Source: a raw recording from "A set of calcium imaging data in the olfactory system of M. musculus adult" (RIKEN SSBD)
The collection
In vivo two-photon GCaMP imaging of sensory neurons, their axon terminals and mitral/tufted cells, made to compare activity under different nasal airflows and odor dilutions. This is one recording of many, not chosen for what it shows; it may be uneventful.
What is filmed: olfactory bulb of a living mouse, mitral/tufted cells (dendrites in glomeruli, inferred); GCaMP variant not recorded. Odor: valeraldehyde 1:10000; airflow: one artificial sniff per 0.6 s (both inferred). Both panels show the same 509 x 24 µm strip. Top: fluorescence (gray, lightly smoothed). Bottom: dF/F against the 41-46 s mean, 4 µm blur: black no change, red +30%, yellow +80%, white +150% or more, blue -25%, cyan -50%. 188 frames, 0.106 s apart, each the mean of 3 scans, cover 41.0-60.8 s of a 315 s recording. Odor onset, first of six presentations, is inferred at about 48 s; no stimulus or breathing trace exists. No motion or bleaching correction; detector offset not subtracted. No structures are labelled.

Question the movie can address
Does fluorescence change around the inferred odor time or with the sniff rhythm, and if so where, when and in which direction?

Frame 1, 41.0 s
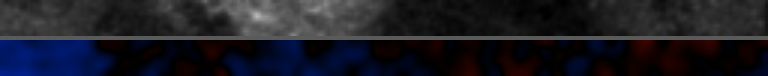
The strip most likely crosses several glomeruli of the olfactory bulb, where mitral and tufted cells receive their input. Sensory neurons sharing one odorant receptor converge on a glomerulus and release glutamate onto the apical dendritic tufts there. The principal cells carry the result to cortex, while periglomerular and granule cells inhibit them. GCaMP reports calcium entering the dendrites through synaptic receptors and voltage-gated channels, so it follows spiking indirectly and with a lag. Rhythmic air movement is also thought to drive sensory neurons without odor, partly by mechanosensation [PMC7378796]. The experiment asks how airflow and valeraldehyde together shape this output.

About seven seconds before the inferred odor onset, the cells appear to be at rest but not silent. One patch roughly 110 µm wide, the size of a glomerulus, is brightest and finely textured, as expected of packed dendrites; darker tissue separates it from dimmer patches at either end. Brightness also depends on expression and depth, so it does not rank activity. The dimmer patch at the near end sits about 10% below its own 41–46 s mean across its whole width, so its tuft calcium is probably in the low phase of an ongoing fluctuation, possibly sniff-driven. Elsewhere, small deviations of a few percent look like noise.

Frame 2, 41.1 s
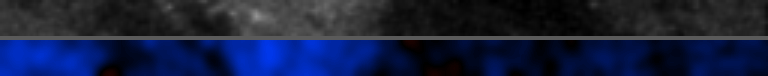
Calcium appears to be falling in the principal-cell tufts of more than one glomerulus, as expected when a burst of input ends, tuft calcium is pumped out and GCaMP releases its own. The brightest glomerulus drops from near its mean to about 17% below it across its width, and the near-end patch deepens from 10% to a similar level. The far-end patch slips from slightly above its mean to about 6% below, while the darker tissue between changes less.

The near-end patch was already low a frame earlier, which hints at glomeruli running at different phases of a shared rhythm, probably sniff-driven. A loss of about 14% in 0.1 s is quick but plausible for a fast GCaMP variant. The fine texture stays in place, which argues against sideways movement, although a small focus shift could contribute. The unsubtracted offset would mute the change in dim tissue. Recurrence every 0.6 s would favour airflow.

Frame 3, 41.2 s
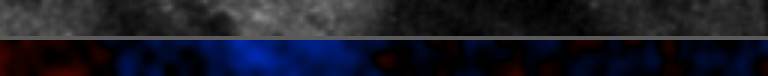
Calcium has probably surged back into the tufts of the near-end glomerulus. Its fluorescence climbs from about 17% below its mean to slightly above it across the whole patch within one frame. A synchronous volley from its sensory axons could do this, because glutamate drives all the tufts sharing a glomerulus together and dendrodendritic coupling binds them. Calcium entry is also fast enough for a 0.1 s rise.

The brightest glomerulus has recovered only part of the way, to about 10% below its mean, and the far-end patch is still slightly low. The near-end patch therefore led both the dip and the recovery, which supports glomeruli running at different phases, as sniff-driven input can produce. This divergence makes a uniform focus or laser change unlikely, but tissue tilting with breathing or pulse remains possible. With odor still nearly seven seconds away, it should not be a valeraldehyde response.

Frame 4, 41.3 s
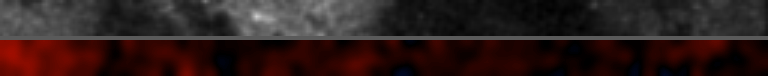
Calcium has probably now surged into the tufts of the brightest glomerulus too, about one frame after the near-end glomerulus. Its fluorescence climbs from about 10% below its mean to about 5% above it across the whole patch, while the near-end glomerulus keeps rising to about 14% above. The far-end patch also turns mildly positive. The same order in fall and recovery fits a shared rhythm reaching each glomerulus at a different latency, about 0.1 s or less here. Such latencies can arise from differences in receptor sensitivity and local inhibition, so air-driven input is plausible.

The darker tissue between glomeruli also brightens weakly. That could be calcium in sparse dendrites or out-of-focus light from the tufts, but it also keeps a strip-wide focus change possible, perhaps with tissue tilt explaining the lag. One dip and rebound cannot establish a rhythm; a near-end dip again around 41.7 s would match the inferred sniff period, though breathing-locked motion could match it too.

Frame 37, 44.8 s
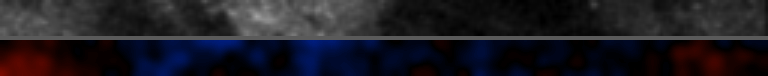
The tufts have kept cycling in the same order since the start, once every 0.6 s, with no sustained change in calcium between cycles. The brightest glomerulus swings from about 15% above its mean to 17% below, and it has just made that fall within 0.2 s. The near-end glomerulus swings almost as far and runs slightly ahead, so it has already rebounded to about 6% above while the brightest is still some 4% below. The far-end patch swings only about 7% either way. Recurrence of this order, still about three seconds before the inferred odor, makes it a baseline rhythm and not noise or a valeraldehyde response.

The near-end peaks at 41.3 and 44.9 s are 3.6 s apart, exactly six inferred sniffs. In the sister recording of the same field with continuous airflow, the 0.6 s cycle is absent, so the rhythm depends on the airflow pulses and not on breathing or pulse. Rhythmic receptor-neuron input, reaching each glomerulus with its own latency, probably drives it. Air pulses could also jog the tissue, but the dendrites shift sideways by only about 0.1 µm within the cycle.

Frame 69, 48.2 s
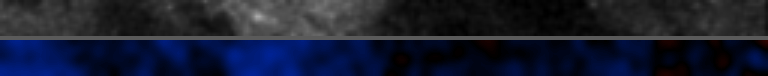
The tufts show no odor response yet: about 0.2 s after the inferred onset, all three glomeruli are still cycling within their baseline range. Near-end calcium signal peaked first, about 13% above its mean. The brightest and far-end glomeruli followed about 0.1 s later at 7–9%, and both the near-end and the brightest are now some 9% below. The far-end patch has slipped only to around its mean, as expected of its weaker cycle. Valeraldehyde may not yet have reached the receptors, and transduction and GCaMP's rise add further delay; these glomeruli may also simply be insensitive to it.

The brightest glomerulus lost about 14% within the last frame, no more than in earlier cycles. Its fine texture and a compact bright spot mostly fade and return together with the rest of the patch, which fits a calcium change shared by many tufts better than one structure leaving focus, though a small focus component cannot be excluded. An odor response should show as a change larger than this cycle or one that outlasts it.

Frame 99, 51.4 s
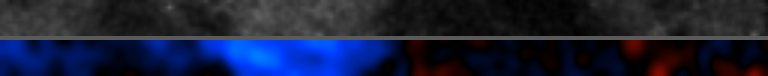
The principal-cell tufts of all three glomeruli have been strongly excited, probably by valeraldehyde, and those of the brightest are now below baseline about 3.4 s after the inferred onset. Calcium signal jumped at about 48.95 s, with the brightest and far-end glomeruli ahead of the near-end one, the reverse of the resting order between near-end and brightest. Two surges peaked near 49.2 and 49.7 s, at about 130% in the brightest, 100% in the near-end and beyond 150% in the far-end glomerulus. A thin process crossing the darker tissue also lit up, probably a principal-cell dendrite. Compact structures within the far-end tissue lit up too, and one lingered to about 51.2 s.

A much smaller pulse near 50.2 s is no bigger than a resting airflow cycle, so it may be that cycle riding on the decay. The two large surges are not necessarily one per sniff, because the sister recording with continuous airflow shows two at similar times.

The brightest glomerulus now cycles between its mean and 27% below, and the near-end one from slightly above its mean to 20% below, while the far-end patch has only returned to its mean. Feedback inhibition of these excited tufts or their sensory axons could cause this. So could weaker glutamate drive: in other work suppressed mitral/tufted calcium nearly always accompanied reduced glutamate [PMC8059884].

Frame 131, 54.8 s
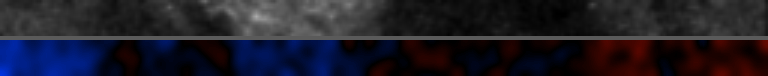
The principal-cell tufts in the brightest glomerulus have recovered from the undershoot, about 6.8 s after the inferred odor onset. Their troughs reached 26% below the mean at 51.9 s, but the average over each cycle was back near baseline by about 52.8 s. The signal has since swung from about 20% above to 21% below, slightly wider than before odor, and is now some 6% below and falling. The mean shows no rebound beyond baseline.

This reversal fits transient inhibition that relaxed, or sensory drive that recovered from adaptation, and it argues against bleaching there. A chance focus shift is also less likely, because the same glomerulus undershoots after odor in the sister recording with continuous airflow, more deeply and for longer.

The near-end glomerulus has not fully recovered: it cycles from only 3–8% above its mean to nearly 20% below, with an average about 6% low. The far-end patch peaks last, at about 10% above its mean and roughly 0.1 s after the brightest. The airflow rhythm and its order therefore outlasted the odor response.

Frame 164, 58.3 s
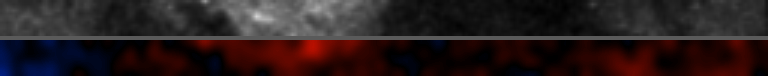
The principal-cell tufts of the brightest glomerulus have stayed in their airflow-driven baseline state and show no late valeraldehyde response about 10 s after the inferred onset. Their calcium signal again swings from about 20% below its mean to nearly 20% above and is now slipping back. The return from the undershoot has therefore lasted several seconds without a rebound, as expected if inhibition or reduced sensory drive was transient.

The near-end glomerulus still cycles lower than at rest, from almost 20% below its mean to only about 2–7% above, and is already falling. Its average has stayed about 6% low since the odor response. Weaker rhythmic input, lasting suppression or slow local drift could each cause this; uniform bleaching is unlikely because the other two glomeruli kept their mean. The far-end patch is at its peak, about 6% above its mean, one frame after the brightest, so the order of the rhythm persists.

Repeating the undershoot at later odor presentations would show whether it belongs to the odor response.

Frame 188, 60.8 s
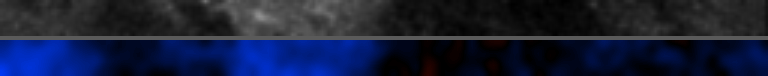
The tufts end the recording in the same ordered rhythm, near its trough, with no lasting valeraldehyde effect in the brightest and far-end glomeruli about 13 s after the inferred onset. Calcium signal in the near-end glomerulus peaked first, only about 5% above its mean, and fell to about 17% below. The brightest glomerulus peaked one frame later at roughly 13% above and has dropped to about 14% below. The far-end patch barely rose and is now about 4% below. The near-end peaks remain lower than the 10–16% seen before odor, so that glomerulus still has not fully returned.

Airflow-driven glutamate release, with glomerulus-specific latencies, probably sets this order. The brightest glomerulus lost about 27% of its mean signal in 0.2 s. It lost more than 40% in a single frame as the first odor surge fell, so the indicator can follow such a decline and tissue motion is not required.

Overall, these glomeruli show an airflow rhythm before and after odor, and one strong excitation from about 48.95 s. An undershoot followed that lasted about 2 s in the brightest glomerulus.

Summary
Sensory axons release glutamate onto mitral/tufted dendrites in each glomerulus, while local interneurons restrain this drive and GCaMP reports dendritic calcium. From 41.0 to 48.9 s, the tufts cycled every 0.60 s, by about 15% either side of their mean in the brightest and near-end glomeruli and about 7% in the far-end one. The near-end glomerulus led the brightest by about 0.06 s.

From about 48.95 s all three glomeruli were strongly excited. Two surges peaked near 49.2 and 49.7 s, at about 130% in the brightest, 100% in the near-end and beyond 150% in the far-end glomerulus. A thin process in the tissue between the brightest and far-end glomeruli lit up with them.

From about 50.5 s the brightest glomerulus fell below baseline, cycling between its mean and -27%, and recovered by about 52.8 s. The far-end glomerulus decayed to baseline without an undershoot. The near-end one stayed about 6% low, and the rhythm continued to 60.8 s.

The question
The movie answers it largely. Fluorescence rises in all three glomeruli about 1 s after the inferred onset, far beyond any baseline swing, stays high for about 1.5 s, and then undershoots in the brightest for about 2 s. The onset was itself inferred from signal timing, so this delay is not a measured latency.

Fluorescence also changes with the sniff rhythm: a 0.60 s cycle, matching the inferred sniff period, runs before and after the odor response. In the sister recording of the same field with continuous airflow this cycle is absent (about 1% at that period against 14–16%), while the odor response remains. The rhythm therefore depends on the airflow pulses. Dendrites move sideways by only about 0.1 µm, so calcium is the likelier source, although a small focus change cannot be excluded. Without stimulus or breathing traces, odor cause and exact sniff phase remain inferred.

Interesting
1. The odor response came as two surges 0.5–0.6 s apart, and continuous airflow also gave two. Pulsed odor delivery or circuit feedback may therefore pace them, and not sniffs alone. A weak third pulse near 50.2 s, seen only with airflow pulses, resembles the resting cycle. I am confident of the surges, not their cause; recording odor concentration at the nose and varying the sniff period would separate these.

2. Only the brightest glomerulus clearly undershot, and it did so under both airflows, so a chance focus shift is unlikely. Periglomerular or granule-cell inhibition, or weaker glutamate release, could do this; in other work suppressed mitral/tufted calcium nearly always accompanied reduced glutamate [PMC8059884]. Imaging glutamate and calcium together, then blocking GABA receptors, would test it.

3. The near-end glomerulus led the resting rhythm but trailed the odor onset, and its odor response was about twice as large with pulsed as with continuous airflow (105% against 49%), while the other two barely differed in the strip averages. Receptor-specific sensitivity to airflow could explain this. Confidence is low with one trial of each; repeating both airflows across the six presentations would test it.

